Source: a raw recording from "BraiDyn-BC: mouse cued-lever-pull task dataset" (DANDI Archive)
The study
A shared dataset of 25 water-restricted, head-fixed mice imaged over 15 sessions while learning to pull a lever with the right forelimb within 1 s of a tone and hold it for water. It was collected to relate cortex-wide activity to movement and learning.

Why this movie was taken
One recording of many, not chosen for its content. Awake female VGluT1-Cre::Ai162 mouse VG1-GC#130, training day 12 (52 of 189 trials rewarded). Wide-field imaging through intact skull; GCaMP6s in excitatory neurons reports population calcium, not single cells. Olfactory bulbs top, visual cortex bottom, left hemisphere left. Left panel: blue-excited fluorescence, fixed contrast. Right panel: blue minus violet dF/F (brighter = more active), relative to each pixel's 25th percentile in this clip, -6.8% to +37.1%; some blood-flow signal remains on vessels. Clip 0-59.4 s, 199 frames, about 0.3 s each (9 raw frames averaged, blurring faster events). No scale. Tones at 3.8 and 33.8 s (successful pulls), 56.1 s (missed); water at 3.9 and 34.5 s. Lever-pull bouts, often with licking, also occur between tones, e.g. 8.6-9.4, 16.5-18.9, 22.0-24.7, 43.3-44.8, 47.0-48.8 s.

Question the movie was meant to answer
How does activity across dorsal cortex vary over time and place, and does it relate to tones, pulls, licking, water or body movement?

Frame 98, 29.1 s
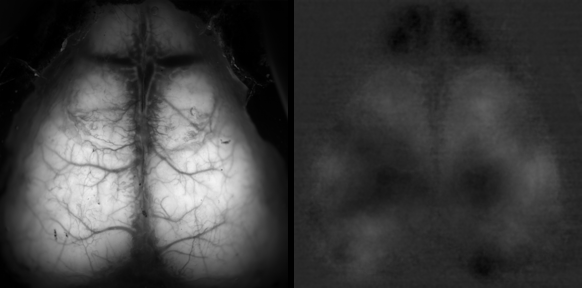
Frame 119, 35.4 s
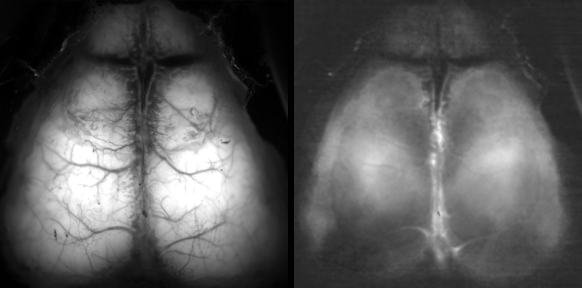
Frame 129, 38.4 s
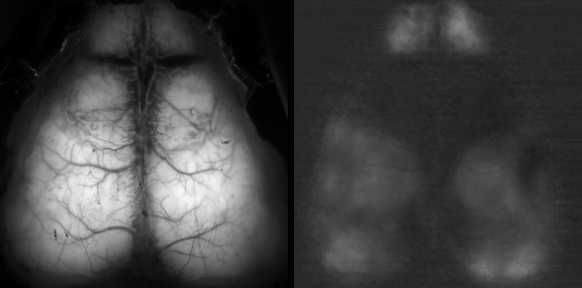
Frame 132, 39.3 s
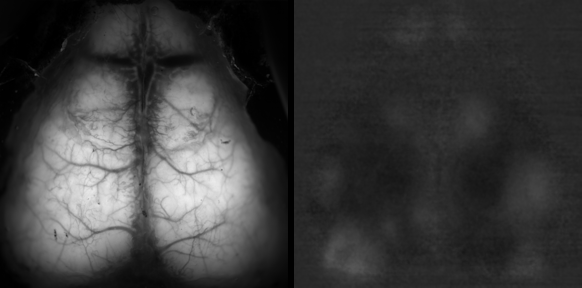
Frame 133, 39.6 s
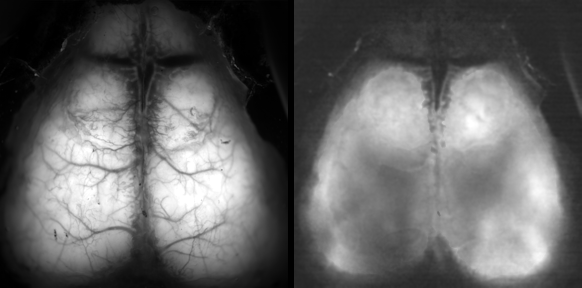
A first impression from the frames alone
A frontal-lateral layout with low central somatosensory cortex appears before movement at several amplitudes, not only as abrupt bursts. The same layout is weak at 29.1 s (pull at 29.3 s), strong at 33.9 s (pull and lick at 34.5 s), moderate at 50.7 s (pull at 51.7 s) and at 54.3 s (lick contacts from 54.9 s). In these frames the lateral foci are discrete and central somatosensory cortex is near or below reference. This suggests a graded preparatory network, perhaps anterolateral motor cortex with orofacial or secondary somatosensory cortex, while limb cortex is held down (inference). Unregistered whisker or jaw movement could produce the same layout, and pulls are frequent enough for some chance coincidence.

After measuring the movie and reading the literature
Front-and-side brain pattern recurs, without clear warning value
Between lever pulls, front and side parts of a mouse's cortex sometimes light up together while the limb area is quiet, but in six one-minute clips this was followed by a pull or lick no more often than other equally quiet moments.

What is untested comes first: whether the animal was already moving its face or posture, because the videos are not in these clips. The test of predictive value that could be run showed no excess.

The layout is seen. At 33.9, 50.7 and 54.3 s both frontal poles and both lateral margins rise while central somatosensory cortex is at or below reference. These three maps resemble each other (about 0.8); 29.1 s is weaker and more diffuse. It is in the uncorrected blue signal, without drift or saturation. Similar maps appear in one other mouse and two earlier sessions of this mouse; by ROI criterion, episodes occur in 5 of 6 clips.

The four examples are not one kind of event. 33.9 s comes 0.1 s after a tone. 29.1 s abuts the pull and leads into a cortex-wide burst. At 50.7 s the frontal signal returns near zero before the pull. Only 54.3 s grows steadily toward licking. Differing amplitudes do not show graded preparation.

Central cortex has a simpler reading than being held down. It follows the load sensor (r = 0.72-0.90, 6 of 6 clips) and is low in stillness. At episode onset it falls a little more than in matched quiet frames (-0.87 vs -0.52, SE of difference 0.31, lower in 16 of 25), so slight extra suppression is not excluded. 'Below reference' is only below each pixel's 25th percentile.

For prediction, stillness is the confound. Matched for low central cortex and time since the last bout, with tone frames removed, 14 of 21 episodes were followed by a pull or lick within 1.2 s, against 14.35 expected (p = 0.67). Only 14 of 58 uncued bouts had a layout in the 1.5 s before. Frame-wise, 21/33 against 158/282 at 1.2 s leans the other way, and a shift test that ignores stillness gives p = 0.039. A modest effect could be missed with 21 episodes, and 0.3 s averaging would merge a short build-up with the movement itself.

I infer brief frontal-lateral events, possibly orofacial or postural, seen against a still animal's low limb cortex. Area names are inferred from position.

Nearest opened paper: PMC9671502 reports negative pre-pull phases with reduced movement. PMC8285666 links much pre-lick activity to preparatory movements. The source paper gives pull-aligned averages, and its figure could not be viewed. What remains new is a description of single events in six one-minute clips. Observation partly confirmed; preparatory-network reading not supported.

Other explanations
- Whisker, jaw or posture movement already under way: about 50% as the cause of the frontal-lateral part; overlaps the main explanation. For: plausible orofacial territory; the source paper says nose and forepaws can move before the pull. Against: no test made.
- Graded preparatory network with limb cortex suppressed: about 10%. For: precedes 14 of 58 uncued bouts; 54.3 s grows toward licks; small extra central fall. Against: 44 of 58 uncued bouts lack it; 14 of 21 episodes vs 14.35 expected; frontal-lateral and central signals are positively correlated over quiet frames in 6 of 6 clips (r = 0.42-0.89), the opposite of a general push-pull relation.
- Tone-triggered response: likely for 33.9 s only (1 of the 4 named frames); timing is the only evidence.
- Blood flow, averaging or display: under 5% for the layout itself (raw blue, no drift). Averaging and reference could still shape its timing and sign: each frame averages 0.3 s, so a shorter build-up merges with the movement burst (16.5, 39.6, 46.8 s), and dF/F below zero means below each pixel's 25th percentile in the clip, not active inhibition. A one-minute excerpt also limits the counts.

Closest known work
- Nearest: PMC9671502 (passages opened), Mitelut 2022. Same: wide-field imaging of self-initiated lever pulls, negative pre-pull phase (motor cortex inhibited from about -5 s, limb cortex most informative), fewer body movements before pulls; isolated paw movements preceded by a motor-cortex rise. Differs: no frontal-lateral layout in the passages read. Left as new: only the single-event layout and its quiet-matched count.
- PMC8285666 (passages opened), Esmaeili 2021. Same: frontal (ALM, wM2) rise before licking; global delay activity largely ascribed to preparatory movements. Differs: cued task; orofacial, not limb, cortex is suppressed.
- PMC12871110 (passages opened). Same: motor and associative motifs up to 1 s before spontaneous forepaw movement. Differs: mutant comparison, no central low described.
- PMC12307678 (opened): source dataset, pull-aligned averages.
- PMC12136752 (abstract only): rostral forelimb-orofacial area, a possible identity for the frontal focus.

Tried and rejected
- Onset-aligned index (min(front, lateral) minus central): before bouts it exceeds circular shifts in several clips, but mostly climbs only toward zero as central cortex falls in stillness; clearly positive only in the main clip. Not accepted as preparation.
- Same-mouse template (mean of 33.9, 50.7, 54.3 s): quiet frames above r = 0.5 followed within 1.2 s in 1/3 (main, own events excluded), 6/7 (other6), 3/4 (other4); base 0.48-0.50. Too few, not independent; four of the seven in other6 are one run through a tone.
- Threshold sweep: 0.57-0.64 layout vs 0.56-0.57 other quiet low-central frames at 1.2 s; 0.20-0.36 vs 0.29-0.30 at 0.6 s.
- Episode-level matched test added for this version: no excess.
- Not run: face video, whole session, atlas registration.
- Thresholds and ROIs were set by hand; the ROI criterion does detect the clear 33.9, 50.7 and 54.3 s cases.

